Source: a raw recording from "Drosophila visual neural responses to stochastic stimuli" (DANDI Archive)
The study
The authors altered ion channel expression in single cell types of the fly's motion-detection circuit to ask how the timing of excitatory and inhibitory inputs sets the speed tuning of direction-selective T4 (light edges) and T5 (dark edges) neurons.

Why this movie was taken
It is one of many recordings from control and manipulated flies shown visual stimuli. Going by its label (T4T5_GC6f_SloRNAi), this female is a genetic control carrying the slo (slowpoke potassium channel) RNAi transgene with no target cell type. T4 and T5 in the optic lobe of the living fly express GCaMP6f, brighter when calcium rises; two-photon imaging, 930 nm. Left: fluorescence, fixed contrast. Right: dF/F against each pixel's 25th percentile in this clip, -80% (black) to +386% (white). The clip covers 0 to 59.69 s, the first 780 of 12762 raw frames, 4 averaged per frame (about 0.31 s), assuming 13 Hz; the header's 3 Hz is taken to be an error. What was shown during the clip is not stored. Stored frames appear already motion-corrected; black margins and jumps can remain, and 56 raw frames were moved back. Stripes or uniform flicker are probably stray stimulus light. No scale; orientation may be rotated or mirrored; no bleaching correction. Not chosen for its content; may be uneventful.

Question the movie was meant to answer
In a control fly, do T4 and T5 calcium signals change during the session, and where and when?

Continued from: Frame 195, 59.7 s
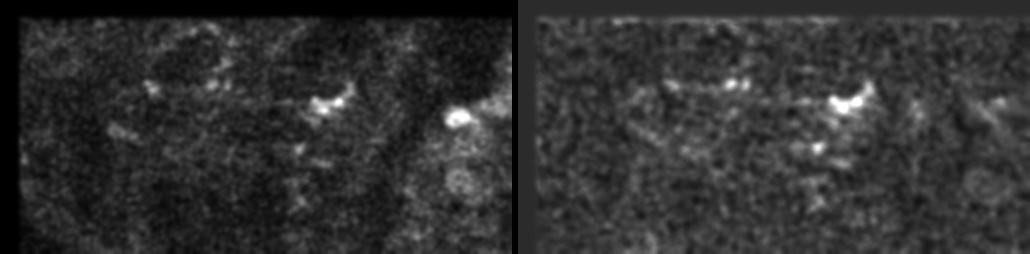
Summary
T4 and T5 neurons compare fast and slow inputs from neighbouring points in space, so that motion in a preferred direction depolarises them and lets calcium enter. slo RNAi has no intended target here, so BK channels should be intact. Calcium activity came in bouts of a few seconds, in swellings that are probably axon terminals, with quiet neuropil between. Three similar bouts began at 7.7, 32.3 and 56.3 s, about 24.3 s apart. Each started in a patch at the border of the imaged field, moved along a column beside the rounded territory and reached a branched mid-neuropil cluster about 3 s later (11.1, 35.1 to 35.4 and 59.4 s). The second also filled a patch facing the territory, ending in one swelling at 36.3 s that was gone by 38.8 s. Two other bouts, at 22.8 to 25 s and 47.4 to 49 s, shared a late patch, again about 24.3 s apart. A diffuse glow, probably leaking screen light, rose during the three similar bouts and fell during the other two. A hooked neurite flared separately at 1.8 and 5.5 s. Brain movement overlapped several bouts and blurred their details.

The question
Yes. Calcium signals in this control fly change locally, repeatedly and on a regular cycle, mostly in the band beside the rounded territory and, more weakly, in a second zone near the varicosity. The strongest evidence is the repeated order of recruitment, together with the swelling at 36.3 s, the cluster and patch at 48.0 to 48.6 s and the handover at 59.4 to 59.7 s, all near the usual plane. Visual drive is very likely: recordings from three other control flies show the same glow cycle and terminal bouts at similar times. The stimulus itself is not stored, so edge direction, direction tuning and speed tuning cannot be read. No sustained calcium rise across the whole neuropil appeared. These controls do not test whether the transgene is harmless.

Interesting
1. The three similar bouts coincide with a brightening scene and the other two with darkening. Moving light edges driving T4 and dark edges driving T5 would explain this, and little activity occurred while the glow stayed level. Fairly sure of the light, less sure of the cell types. Test: align to the stimulus log and label T4 or T5 alone.

2. Activity travels in order, as expected of terminals mapped by visual position. The territory-facing patch joined strongly only in the second of the three bouts, so edge direction may have differed between sweeps. Low confidence, given movement. Test: edges in known directions.

3. Brain movement accompanies several bouts (11, 34 to 35, 57 to 59 s). The fly may move in response to the stimulus, and movement distorts signals, but bouts also start with the plane steady. Moderate confidence. Test: track behaviour, with a calcium-insensitive second fluorophore.

